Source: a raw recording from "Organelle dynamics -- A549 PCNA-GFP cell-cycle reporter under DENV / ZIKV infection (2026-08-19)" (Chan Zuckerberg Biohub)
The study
Live A549 human lung adenocarcinoma cells, endogenously tagged with PCNA-GFP, were left uninfected or infected with dengue or Zika virus at MOI 5 (70,000 cells seeded per well) and imaged in 3D on the mantis correlative label-free and light-sheet microscope.

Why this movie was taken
It is one field of 25 from the dengue well (B3), in a collection made to follow a cell-cycle reporter under infection; uninfected (B2) and Zika (B4) wells were filmed the same way. Nobody chose it for what it shows. Left: PCNA-GFP fluorescence (white), a reporter of S-phase DNA replication foci. Right: label-free phase of the same field, one plane. No channel reports which cells are infected. 67 frames, 30 min apart, from 5 to 38 h after infection; 0.227 µm per pixel. Virus was added before filming. Fluorescence is a projection that may not span the cells' whole depth, shown at gamma 0.55 with fixed contrast; the brightest parts can saturate. Bleaching, drift and focus are uncorrected. Fields of one well can overlap.

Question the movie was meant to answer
How do the PCNA signal, its pattern in the cells, and the cells' shape and number behave over time after exposure to dengue virus, and does this differ from uninfected cells?

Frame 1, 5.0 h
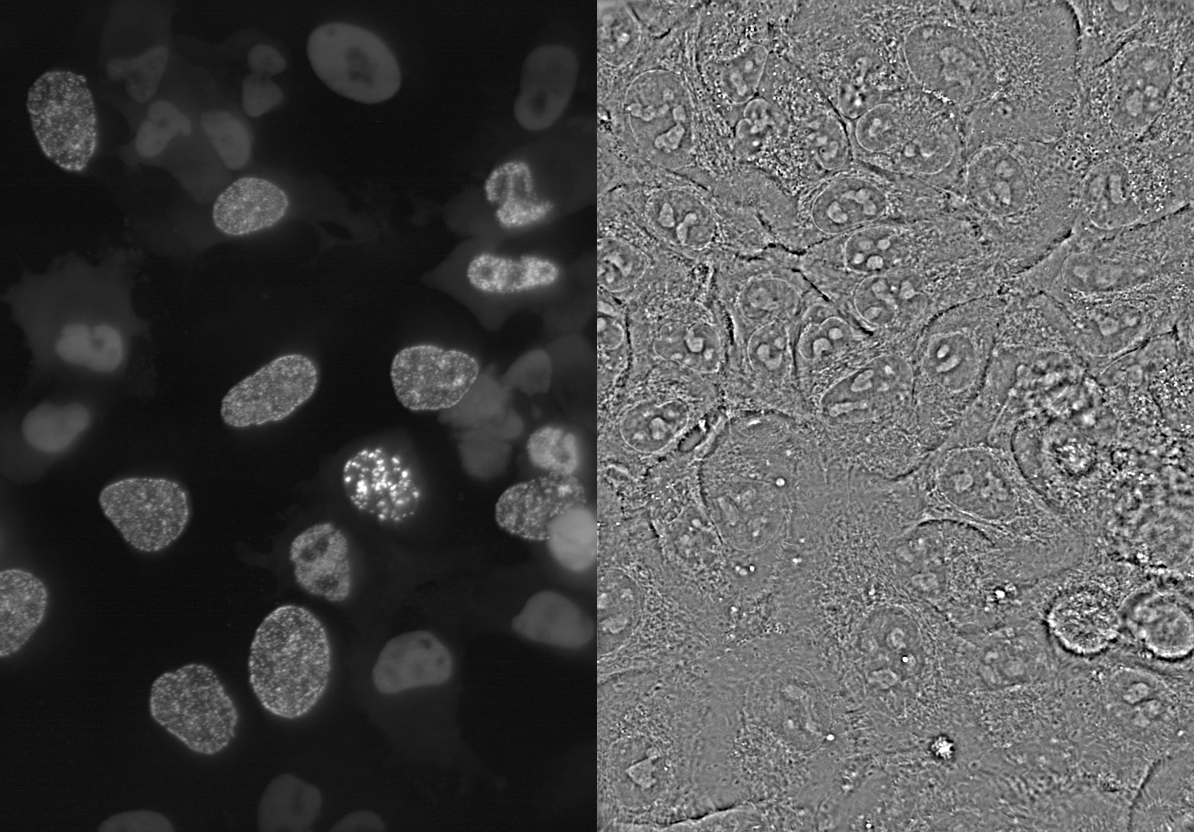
These A549 lung carcinoma cells replicate their DNA once per division cycle. PCNA, the sliding clamp that holds DNA polymerases on the template, is diffuse in the nucleus in G1 and G2 and gathers at replication sites during S phase. Early S typically gives many fine foci, mid S adds foci along the nuclear and nucleolar edges, and late S leaves fewer, larger clusters over late-replicating heterochromatin. Dengue is an RNA virus that copies its genome on remodelled ER membranes in the cytoplasm, so any effect on PCNA would be indirect, through cell-cycle control, stress, interferon signalling or death.

At 5 h the population is asynchronous and actively replicating. Roughly half of the PCNA-visible nuclei carry foci, most of them fine and scattered, some with a lit rim suggesting mid S. One central nucleus holds coarse, bright clusters, as expected in late S. Others show smooth, dimmer PCNA, so they are probably in G1 or G2, which this signal alone cannot separate. Phase shows a nearly confluent, spread layer with prominent nucleoli, including many nuclei with no detectable PCNA-GFP, so the reporter follows only a subset of cells. Two rounded cells near a granular heap could be mitotic, dying or detaching. Nothing here identifies infected cells, and dengue replication is probably still early.

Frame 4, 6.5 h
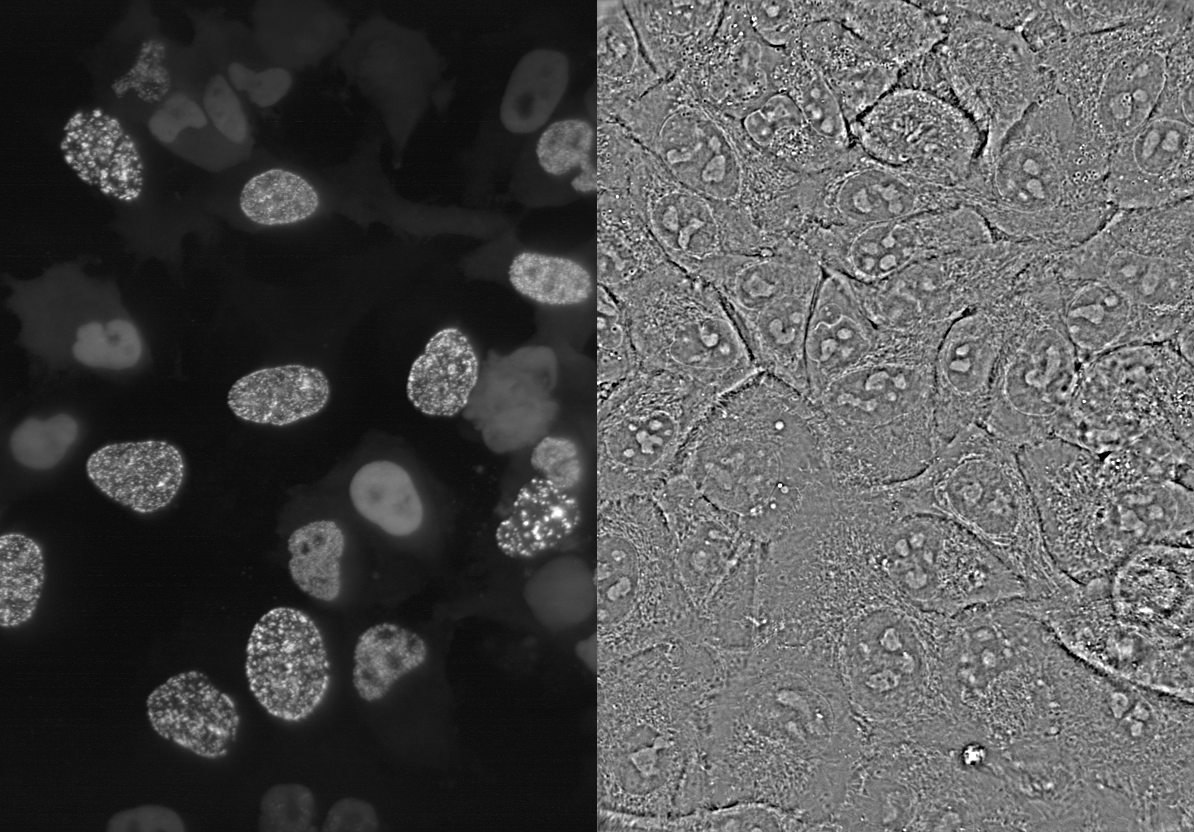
The cells are moving through replication without any visible block. The central late-S nucleus loses nearly all its clusters within 30 min, keeps a few residual spots, and is evenly lit by 6.5 h. Its last heterochromatin has probably finished copying, releasing PCNA as it enters G2. Two other nuclei enter S phase: a small one at the upper left and one below the former late-S cell switch from smooth PCNA to foci by 5.5 h. Several S-phase nuclei coarsen as replication moves to later domains, most clearly the large upper-left one and the right-edge one just below the granular heap.

Two smooth, presumably G2, nuclei go into mitosis. Near the top, the cell is round by 6.0 h and its PCNA dim and spread, as expected after nuclear envelope breakdown; by 6.5 h two faint patches there are probably its daughters. At the right edge, a bright smooth nucleus disperses its PCNA by 6.0 h and its cell is round at 6.5 h.

This smooth passage from clusters through G2 to mitosis is ordinary cycling. Any effect of dengue cannot be judged yet.

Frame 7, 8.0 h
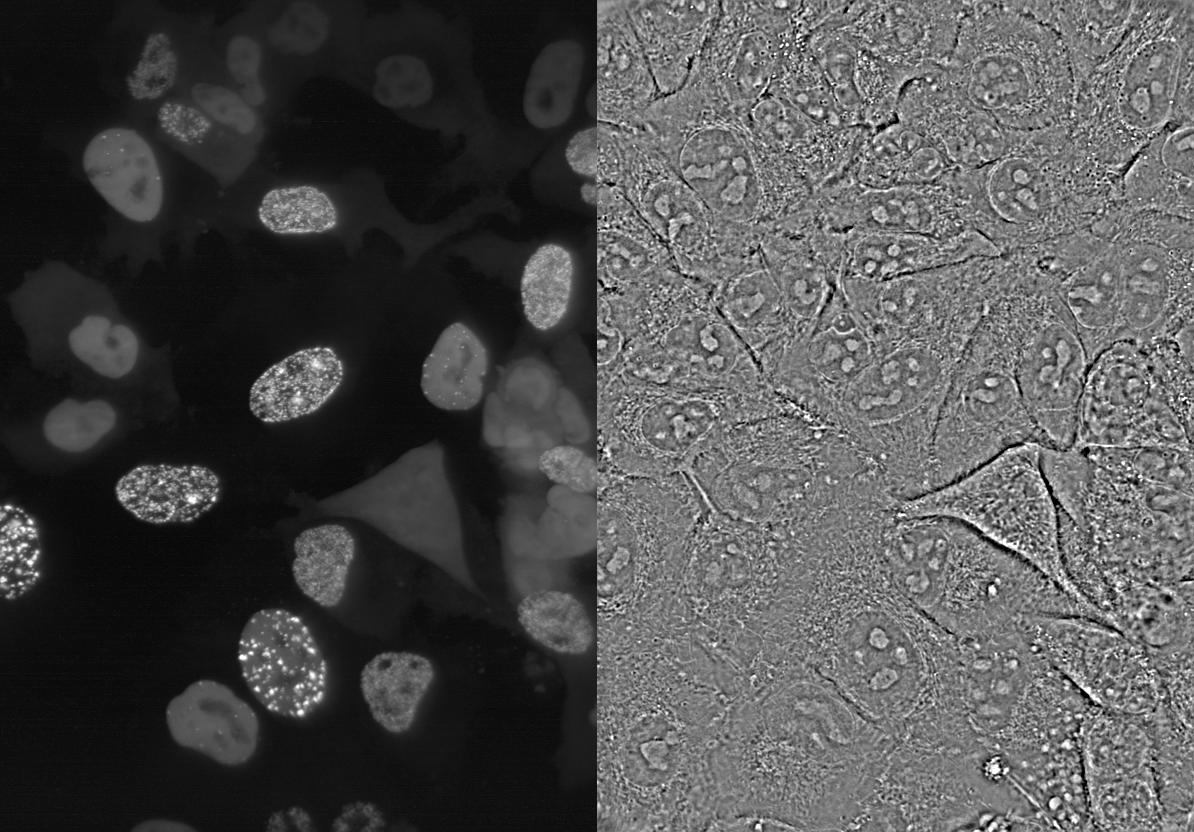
Replication is finishing in a wave of cells, and the former late-S nucleus at the centre has now reached mitosis. At 8.0 h its PCNA spreads through a contracted, triangular cell with no nuclear outline, as expected after envelope breakdown. Its G2 therefore lasted only about 2 to 2.5 h, so this cell shows no G2 arrest.

Four S-phase nuclei lose their coarse clusters, the right-edge one by 7.0 h, the upper-left one by 7.5 h, and the lower-left one and the one beside the granular heap by 8.0 h. Each keeps smooth PCNA with at most a few spots, probably because the clamp is unloaded as the last heterochromatin is copied. The large oval nucleus is close behind, its foci now fewer and brighter. A small upper-left nucleus enters S at 8.0 h.

PCNA refills two nuclei near the top, supporting the earlier division. A cell lacking detectable PCNA-GFP also appears to divide by 7.0 h. Dengue has imposed no obvious general block.

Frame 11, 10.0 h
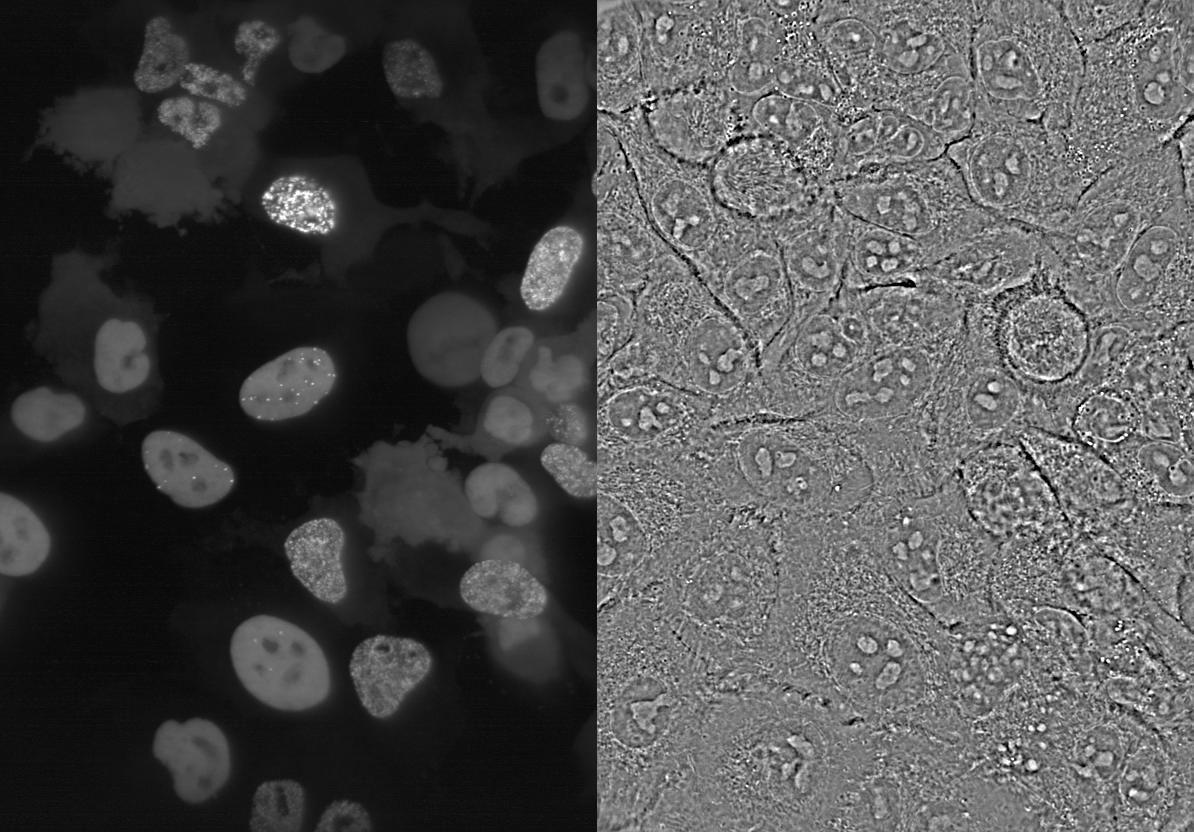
The cells carry replication through into division, which confirms that nuclei turning smooth after coarse foci are in G2. The central contracted cell is round by 8.5 h, with a faint dark band where condensed chromosomes probably exclude free PCNA. It has become two daughters by 9.0 h, and these flatten with ruffled edges while PCNA is still spread through them. The upper-left G2 cell rounds by 9.5 h and has split by 10.0 h. The cell beside the granular heap rounds by 10.0 h, its PCNA dispersed. Both enter mitosis about 2 h after losing their clusters, so G2 is again short.

Four more nuclei reach the end of S: the large oval one by 8.5 h, the left-edge one by 9.0 h, and two central ones by 10.0 h. Each sheds most of its clusters within about 30 min. Near the top, one nucleus coarsens toward late S, while at least three smooth ones gain foci. The two fine-patterned nuclei below the dividing cell change little, consistent with a longer early-to-mid S. Dengue exposure still shows no general block, though infection status is unknown.

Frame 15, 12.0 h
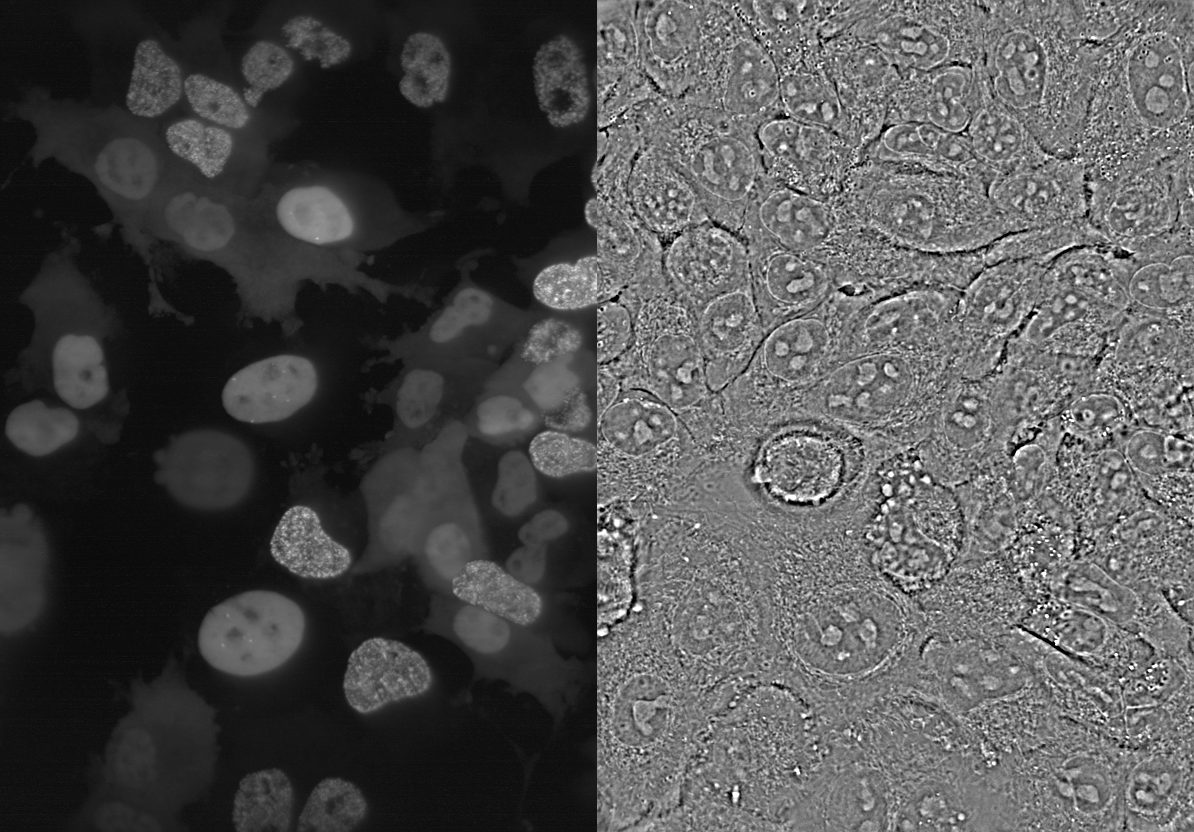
The cells keep turning completed replication into division. The cell beside the granular heap divides by 10.5 h and its neighbour is rounded then; the lower-left cell splits by 11.0 h, with retraction fibres still anchoring it. PCNA refills most daughters' nuclei as envelopes re-form and stays dim and smooth, as expected in early G1. The neighbour goes from an intact nucleus to two refilling ones in about 1 h, so mitosis is brisk. The central cell that divided at 9.0 h is an exception: it has respread as a broad, ruffled body in which PCNA is still spread through the cytoplasm 3 h later, so import has been slow or cytokinesis faulty.

The central nucleus that finished S by 10.0 h and the left-edge one that finished by 9.0 h both show dispersed PCNA at 12.0 h, giving G2s of roughly 2 and 3 h. The large oval nucleus, about 3.5 h past its clusters, has not divided; one slower cell is not evidence of arrest.

Near the top, the late-S nucleus merges its foci into fewer, larger clusters, then loses them by 11.5 h. Three smooth nuclei gain foci between 10.5 and 11.0 h, so S entry also continues. A vesicle-filled body now overlaps the bean-shaped S-phase nucleus, possibly a dying neighbour; that nucleus keeps its foci.

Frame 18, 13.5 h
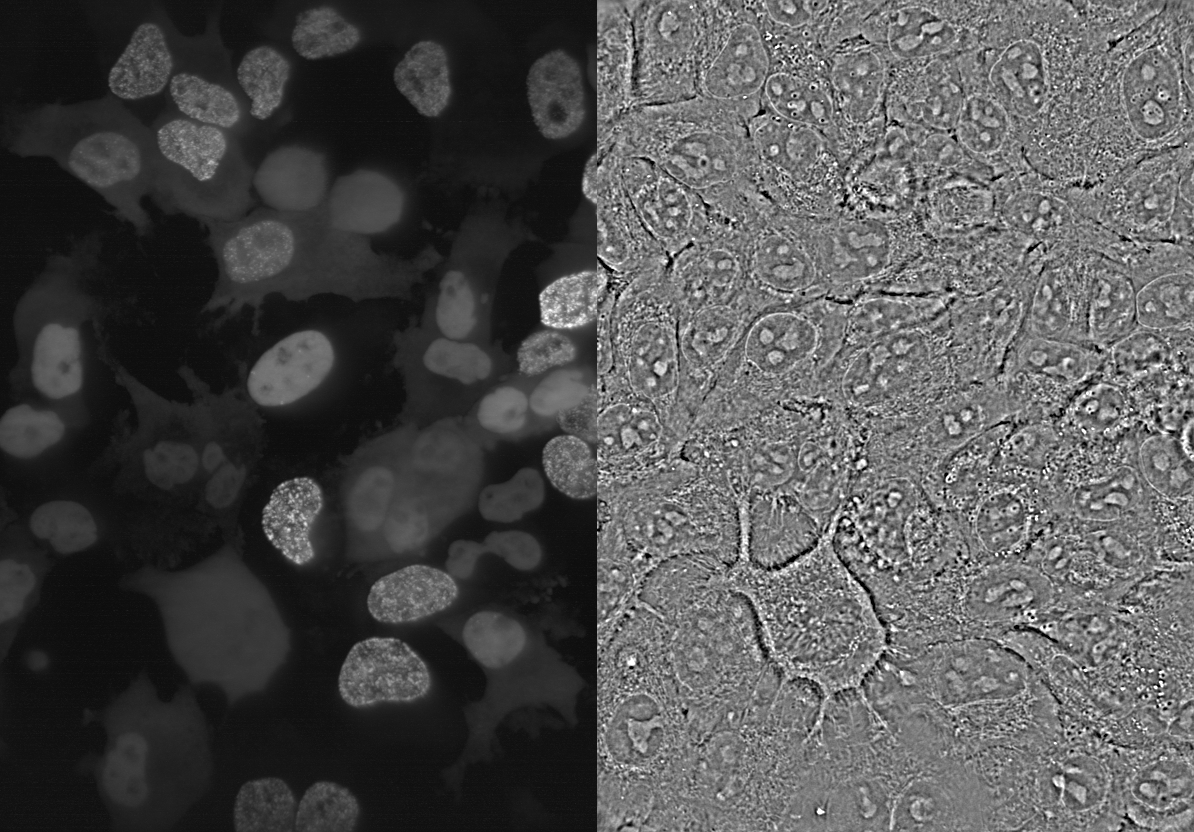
The cells are still completing division, and new daughters are already starting to replicate. The central rounded cell splits by 12.5 h and its daughters spread within another half hour. PCNA refills one oval nucleus and one that looks lobed or broken into pieces, possibly from chromosome missegregation. The left-edge cell also has daughter nuclei by 13.5 h.

The bright nucleus near the top, clear of clusters by 11.5 h, disperses its PCNA by 13.0 h and is two rounded daughters by 13.5 h, a G2 of roughly 1.5 h. The large oval nucleus loses its outline by 13.5 h as the cell pulls in, leaving retraction fibres. Its G2 lasted about 5 h: delayed, not arrested.

Beside the dividing pair near the top, a smooth nucleus gains foci by 13.0 h. It is a daughter of the upper-left cell that split at 10.0 h, so its G1 lasted only about 3 h. The bean-shaped nucleus coarsens, probably moving toward late S. Right of it, the body left by the 9.0 h division finally shows three dim nuclei, so PCNA took about 4 h to return to them; the shared cytoplasm suggests failed cytokinesis or overlapping cells. Rare division errors in A549 cannot be tied to dengue here.

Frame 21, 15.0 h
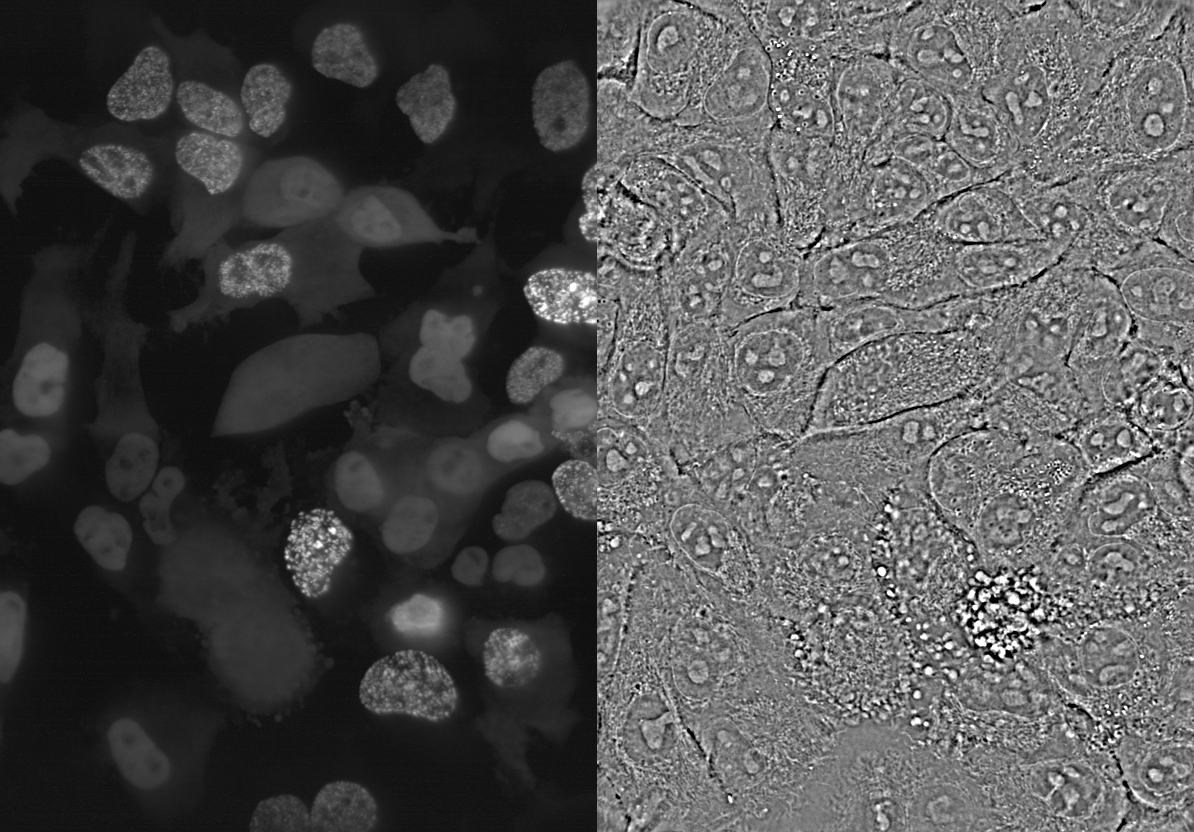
A cell replicating its DNA dies, the clearest death so far. The oval nucleus between the bean-shaped and lower S-phase nuclei still has fine foci at 13.5 h. They fade by 14.0 h and are nearly gone by 14.5 h without a coarse late-S stage, so replication was probably shut down rather than completed. By 15.0 h the nucleus has collapsed to a small bright remnant inside a heap of blebs, as expected in apoptosis. One death, with infection status unknown, cannot be blamed on dengue.

Neighbours keep cycling. The slow large cell rounds by 14.0 h, has split by 14.5 h and is flattening at 15.0 h with PCNA still dispersed. The bright central nucleus indents at 14.5 h, then releases its PCNA into a spindle-shaped cell, probably entering mitosis. It shed its clusters at 10.0 h, so this is a second cell with a G2 of about 5 h, well beyond the 1.5 to 3 h of the others. PCNA refills the nuclei of the pair near the top. Both daughters of the 10.0 h division are now in S phase, the second from about 14.0 h. A smooth nucleus at the lower right gains foci by 14.5 h, while the bean-shaped one builds larger clusters.

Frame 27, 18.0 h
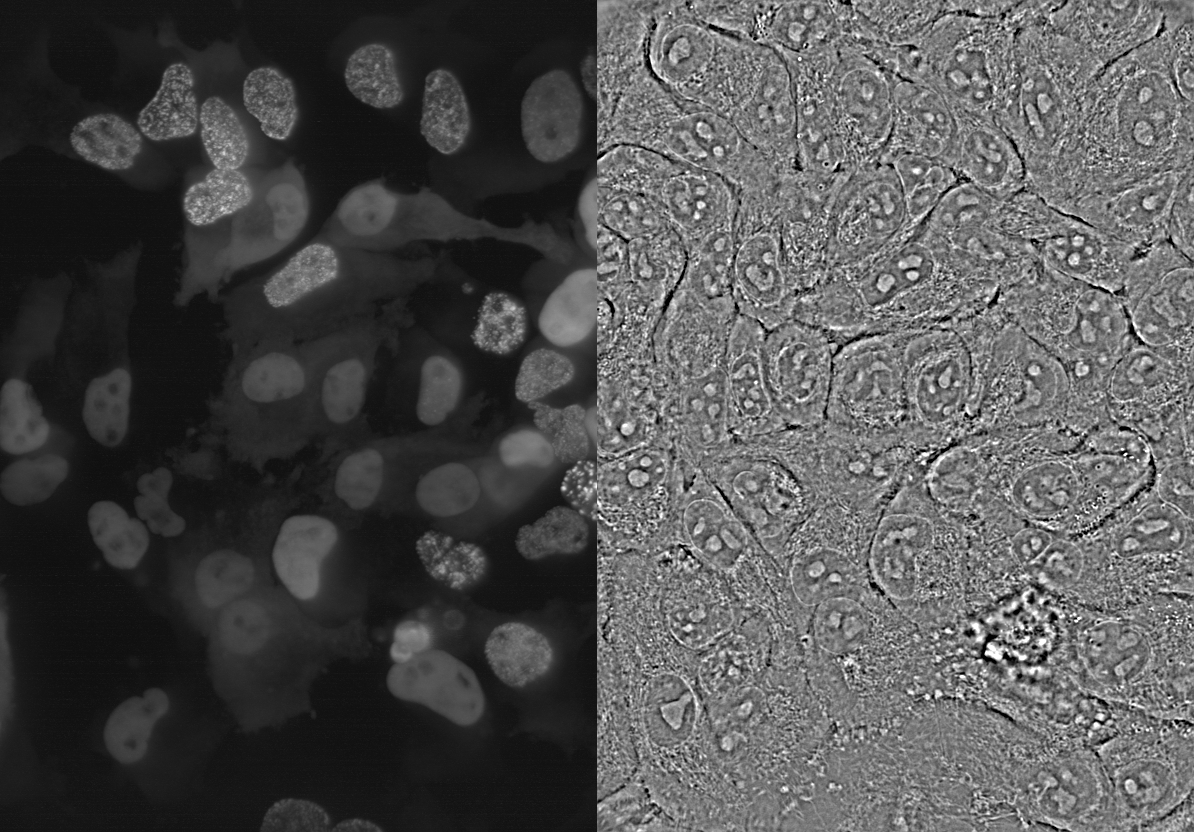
The cells are finishing S phase in another cluster, and one more division is completed. The bean-shaped nucleus condenses its foci into fewer, larger clusters and clears them by 16.5 h. The right-edge nucleus and the one beside the dead cell follow by 17.0 h. All three now hold bright, smooth PCNA, probably in G2. The survivor beside the dead cell entered S at 5.5 h, so it copied its genome in about 11.5 h.

The spindle-shaped central cell rounds by 15.5 h, has divided by 16.5 h with blebbing daughters, and refills both nuclei with PCNA from 17.0 h. The slow large cell's daughters have also rebuilt their nuclei.

S entry continues. Right of the dividing cell, the two abutting nuclei are sisters born at 10.5 h; the upper gains foci by about 17.0 h, a G1 of some 6.5 h, while the lower stays smooth. Near the right, two small abutting nuclei gain foci by 17.5 h, apparently together, as expected if they share cytoplasm. The dead cell breaks into bodies. No general dengue block is evident at 18 h.

